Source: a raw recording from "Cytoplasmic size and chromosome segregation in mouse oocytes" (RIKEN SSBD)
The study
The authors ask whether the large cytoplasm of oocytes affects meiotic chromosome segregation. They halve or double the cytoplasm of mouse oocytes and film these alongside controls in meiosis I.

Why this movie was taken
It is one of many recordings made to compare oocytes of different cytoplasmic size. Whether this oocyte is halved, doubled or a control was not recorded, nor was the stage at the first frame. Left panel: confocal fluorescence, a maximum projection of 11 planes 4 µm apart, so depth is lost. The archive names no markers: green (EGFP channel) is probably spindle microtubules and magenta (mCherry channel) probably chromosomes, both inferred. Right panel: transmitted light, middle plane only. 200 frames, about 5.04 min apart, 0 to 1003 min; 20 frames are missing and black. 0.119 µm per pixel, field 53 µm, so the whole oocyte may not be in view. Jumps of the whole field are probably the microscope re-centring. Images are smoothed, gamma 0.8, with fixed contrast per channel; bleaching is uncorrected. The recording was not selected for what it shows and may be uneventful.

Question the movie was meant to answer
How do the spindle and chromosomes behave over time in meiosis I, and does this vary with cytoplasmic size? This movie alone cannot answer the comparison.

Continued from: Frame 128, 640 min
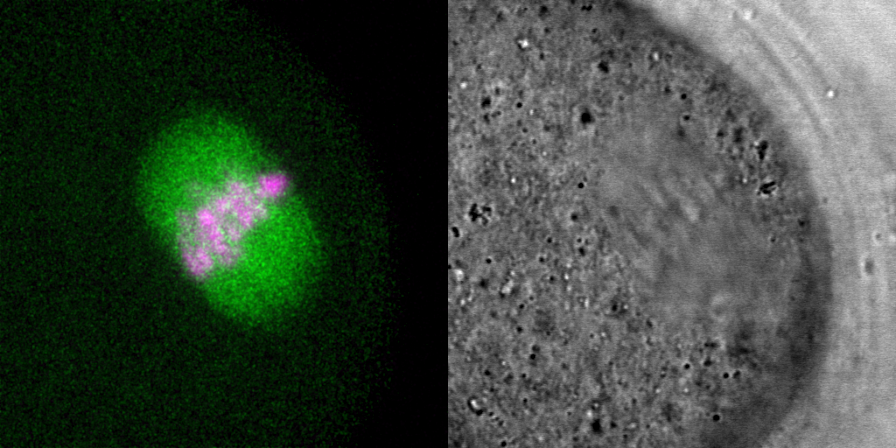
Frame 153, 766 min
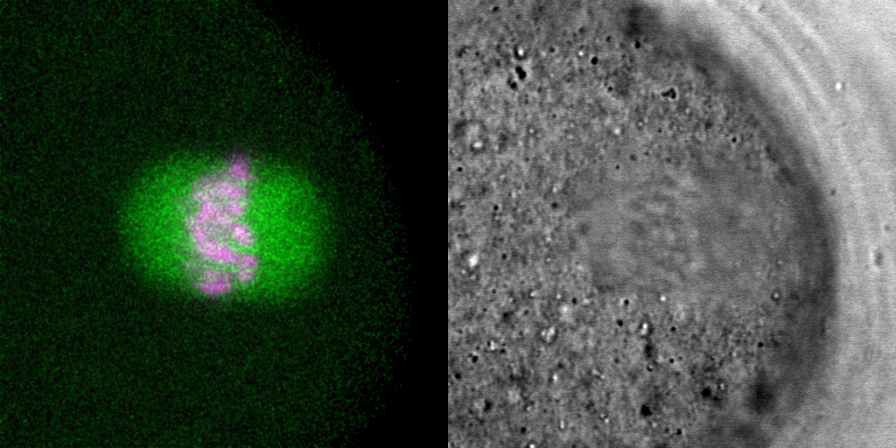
The oocyte is still restraining anaphase, now 11.5–12 hours after germinal vesicle breakdown, and its metaphase I-like plate fluctuates without separating homologues. The probable bivalents spread into a looser band about 680–711 min, tightened by 721–726, loosened again at 731–756, and are drawing together now. Some look like paired lobes across the equator, but no gap divides two sets, so stretched bivalents or an obliquely viewed plate explain this better than anaphase onset. In other mouse oocytes anaphase comes about 7–9 h after breakdown (PMC6168559), so this one is late; continued checkpoint signalling or weak APC/C activation is the likely cause, and culture or imaging stress could contribute.

The compact flank bivalent stayed level with the plate to 746 min and is dimmer at 766, perhaps through depth or rotation.

Spindle and plate have turned about 50°, in two steps by 680 and after 746 min, pointing one pole toward the cortex, roughly 7 µm away. The zona barely moved, so the spindle rotated or the oocyte rolled inside it. The spindle centre remains about 18 µm from the cortex, so this reorients a pole without bringing the spindle closer.

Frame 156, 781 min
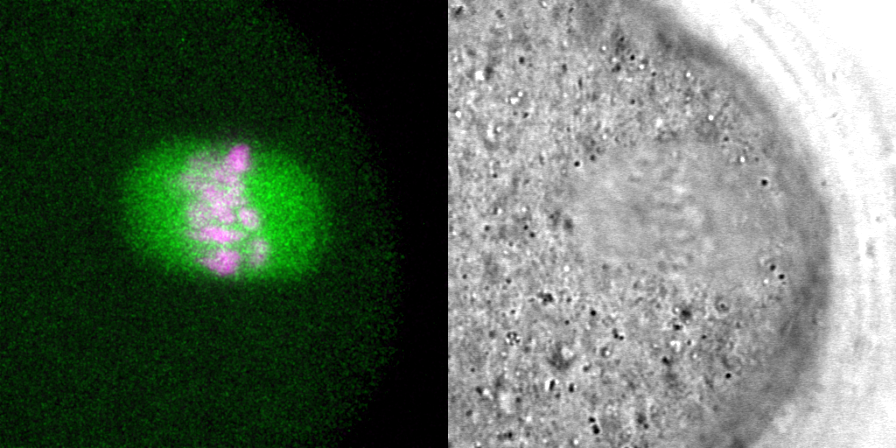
The oocyte is still holding off anaphase about 12 hours after germinal vesicle breakdown, and its metaphase I-like band has loosened slightly again. One probable bivalent near the flank now lies a micrometre or two closer to the cortex-facing pole, with a visible gap from the main band by 776 min, and its neighbour also stands out more clearly. The band has become more diffuse on its deeper side, so the bivalents span about 9–10 µm along the axis, against 8–9. Unequal kinetochore pulls could displace single bivalents like this, but the spindle also tilted by roughly 10°, and such a small spread is within earlier fluctuations. No gap divides two homologue sets.

A compact flank body is bright again. If it is the bivalent that dimmed at 766 min, changing depth or rotation is more likely than loss.

The spindle stays about 25 by 17–18 µm, with its near pole still 6–7 µm from the cortex, so migration has not resumed.

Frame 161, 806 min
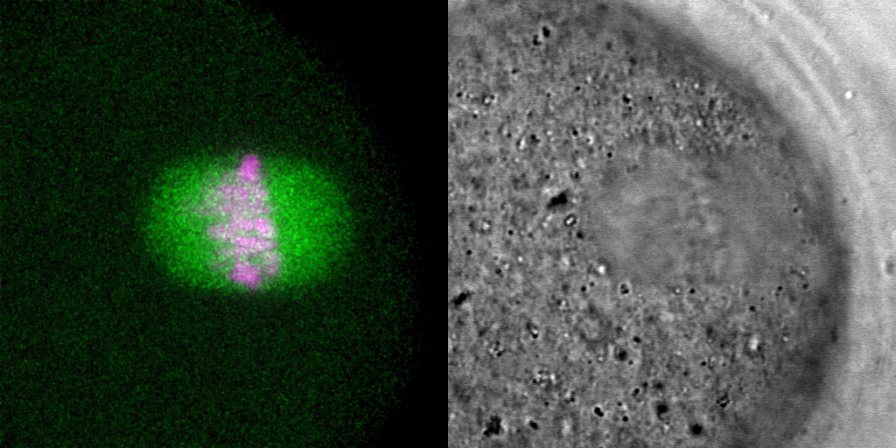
The oocyte is still restraining anaphase, about 12.5 hours after germinal vesicle breakdown, and has evened out the cortex-facing side of its metaphase I-like band. The probable bivalent that was set apart near the flank at 781 min had joined the band by 796 and lies almost level with its edge now, so its displacement was brief. Rebalanced kinetochore pulls could have drawn it back, but the spindle also turned by roughly 5–10°, which could close the gap in projection.

The deeper side remains diffuse, keeping the full spread near 9 µm, and several bivalents are drawn out parallel to the axis. Transmitted light shows matching bodies most clearly at 796 min, consistent with continued tension on paired homologues. No gap separates two sets, so cohesin is probably still intact.

The spindle stays about 25 by 16–17 µm. Its near pole is perhaps 5–6 µm from the cortex and its centre about 17–18 µm, within earlier variation, so there is no further approach.

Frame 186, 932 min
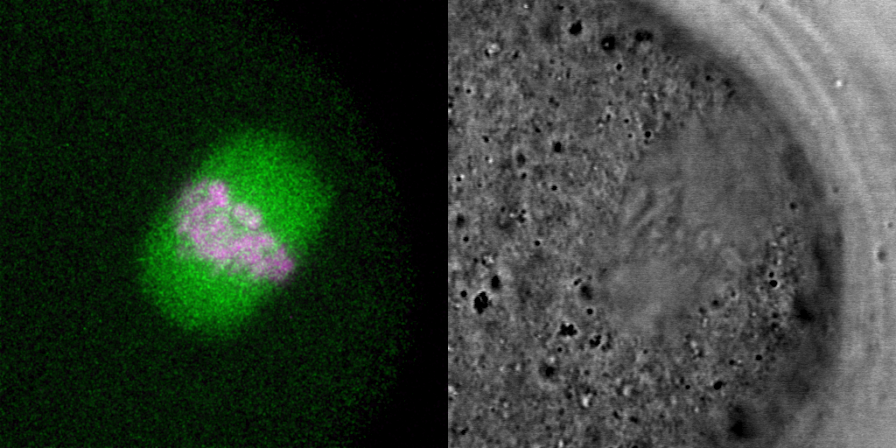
The oocyte is still restraining anaphase about 14.5 hours after germinal vesicle breakdown; it is turning its spindle without separating homologues. Spindle and band swung together by roughly 50°, mostly between 827 and 867 min, with little change afterward. The zona stayed nearly still, so the spindle rotated or the oocyte rolled within it.

During the turn, the probable bivalents looked drawn out along the axis and spread over about 10 µm, with matching streaks in transmitted light; the band then tightened to 7–8 µm. At 932 min its outline is less even, broader toward one flank, and one rounded, ring-like body bulges toward the cortex-facing pole. Oblique viewing or modest slipping could explain this; no gap divides two sets.

The spindle is still about 26 by 17 µm. Its near pole lies 5–6 µm and its centre about 18–19 µm from the cortex, so it has come no closer, and no polar body is in view. Prolonged metaphase I arrest is increasingly likely, through continued checkpoint signalling or insufficient APC/C activity; imaging stress remains possible.

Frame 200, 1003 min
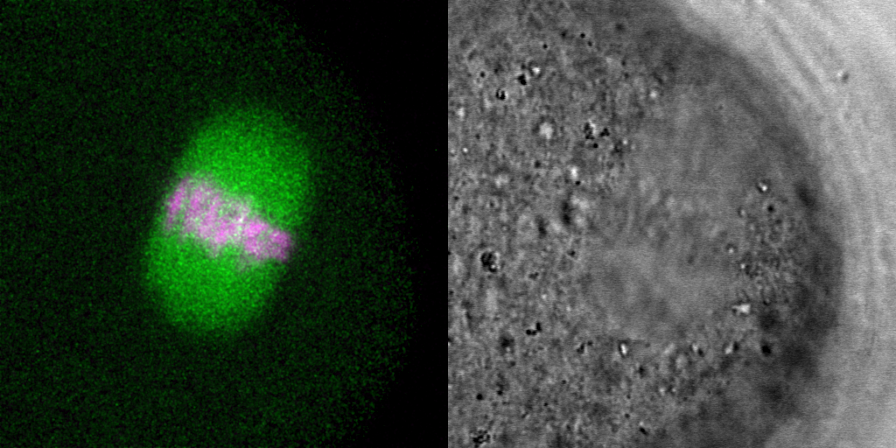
The oocyte ends the recording still in metaphase I, 15.5–16 hours after germinal vesicle breakdown, with its bivalents evened into a tighter plate. The ring-like body that bulged toward the cortex-facing pole at 932 min was no longer distinct by 958, so it probably slipped back or rotated out of profile. The compact flank bivalent stood slightly apart from 943 to 968 min and now adjoins the band, about 6–7 µm deep. Spindle and plate turned together by roughly 15°, mostly by 978, so a more edge-on view could contribute to the narrowing.

Several bivalents remain drawn out along the axis, with faint matching streaks in transmitted light, consistent with cohesin still holding homologues under tension. The spindle is about 28 by 16–17 µm, its centre still 18–19 µm from the cortex, much where the early shift left it at 141 min.

No anaphase, polar body or completed migration was seen, so this oocyte assembled a bipolar spindle, moved it part-way to the cortex and aligned its bivalents but did not complete meiosis I. Persistent checkpoint signalling, insufficient APC/C activity or imaging stress could explain the arrest; its link to cytoplasmic size is unknown.

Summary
This oocyte left prophase arrest, built a bipolar spindle without centrioles, moved it part-way to the cortex and aligned its bivalents, but did not complete meiosis I. The germinal vesicle broke down between 55 and 71 min. Microtubules, by their probable marker, appeared among the condensing chromosomes by 76 min and formed a dense mass by 91. It rounded into an apolar ball (111–141 min) with many bivalents near its margin. Over the same half hour the ball moved off-centre, from about 28–30 µm to 19 µm from the nearest visible cortex. It stretched into a blunt ovoid by 156 min, probably through microtubule sliding and sorting of organizing centres. The bivalents gathered toward the equator from 207 to 242 min, many drawn out along the axis as expected if homologous kinetochores are pulled oppositely. The band scattered at 287–297 min, approached a plate by 368, loosened repeatedly, and was tighter from about 514 min, with later fluctuations. Spindle and plate turned together several times, while the spindle centre stayed roughly 14–20 µm from the cortex. At 1003 min, 15.5–16 hours after breakdown, homologues remained unseparated, probably because the checkpoint stayed active or APC/C activity was insufficient.

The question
The movie partly answers the question: it shows behaviour over time in one oocyte, but cannot compare cytoplasmic sizes. The visible outline fits a cell about 70 µm across, in the usual 70–80 µm range for mouse oocytes (PMC4728387) and larger than one of the other recordings in the set (about 59 µm); this argues against a doubled cell, but its class was not recorded. The frame at 0 min shows the intact nucleus; 141 min, the off-centre ball; 156 min, elongation with an early, loose belt; 282 min, a shorter spindle with a continuous but uneven band; 640 and 1003 min, a metaphase I-like plate. Alignment was slow and reversible, and no anaphase or polar body was seen, so segregation accuracy cannot be judged. The projection hides depth, so some loosening may be tilt, and correct kinetochore attachment was not tested. Marker identities are inferred.

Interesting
1. Arrest despite alignment. The band was near-plate from 514 min, yet anaphase had not begun eight hours later. Another oocyte in the set separated its homologues 9.5–10 h after breakdown, and 7–9 h is reported elsewhere (PMC6168559). A few faulty attachments could sustain the checkpoint, or APC/C could be weak. The absence of anaphase is clear; its cause is uncertain. Mad2 and securin reporters, an Mps1 inhibitor and oocytes imaged at lower light dose would separate these explanations from imaging stress.

2. Early, incomplete migration. The apolar ball moved about 10 µm off-centre within 1.5 h of breakdown, while a peripheral spot kept its place on the cell outline, so rolling is unlikely. In other mouse oocytes migration follows bipolarization, at 4–7 h (PMC6168559); here that period brought little lasting approach. Displacement is well supported in projection; its driver is unknown. F-actin imaging and formin-2 inhibition would test it. Later swings of 30–50° could be spindle rotation or oocyte rolling; cortical landmarks would tell.

3. Unsteady spindle shape and plate. The spindle went from about 28 µm long to 24 by 21 µm between 247 and 257 min, and was 28 µm again by 514; the band also scattered during the swing at 287–297 min and loosened at 489 as the spindle rounded. Pole forces and alignment may be coupled, but tilt could produce much of this. Confidence is low to moderate; finer z-stacks with pole and kinetochore markers would test it.

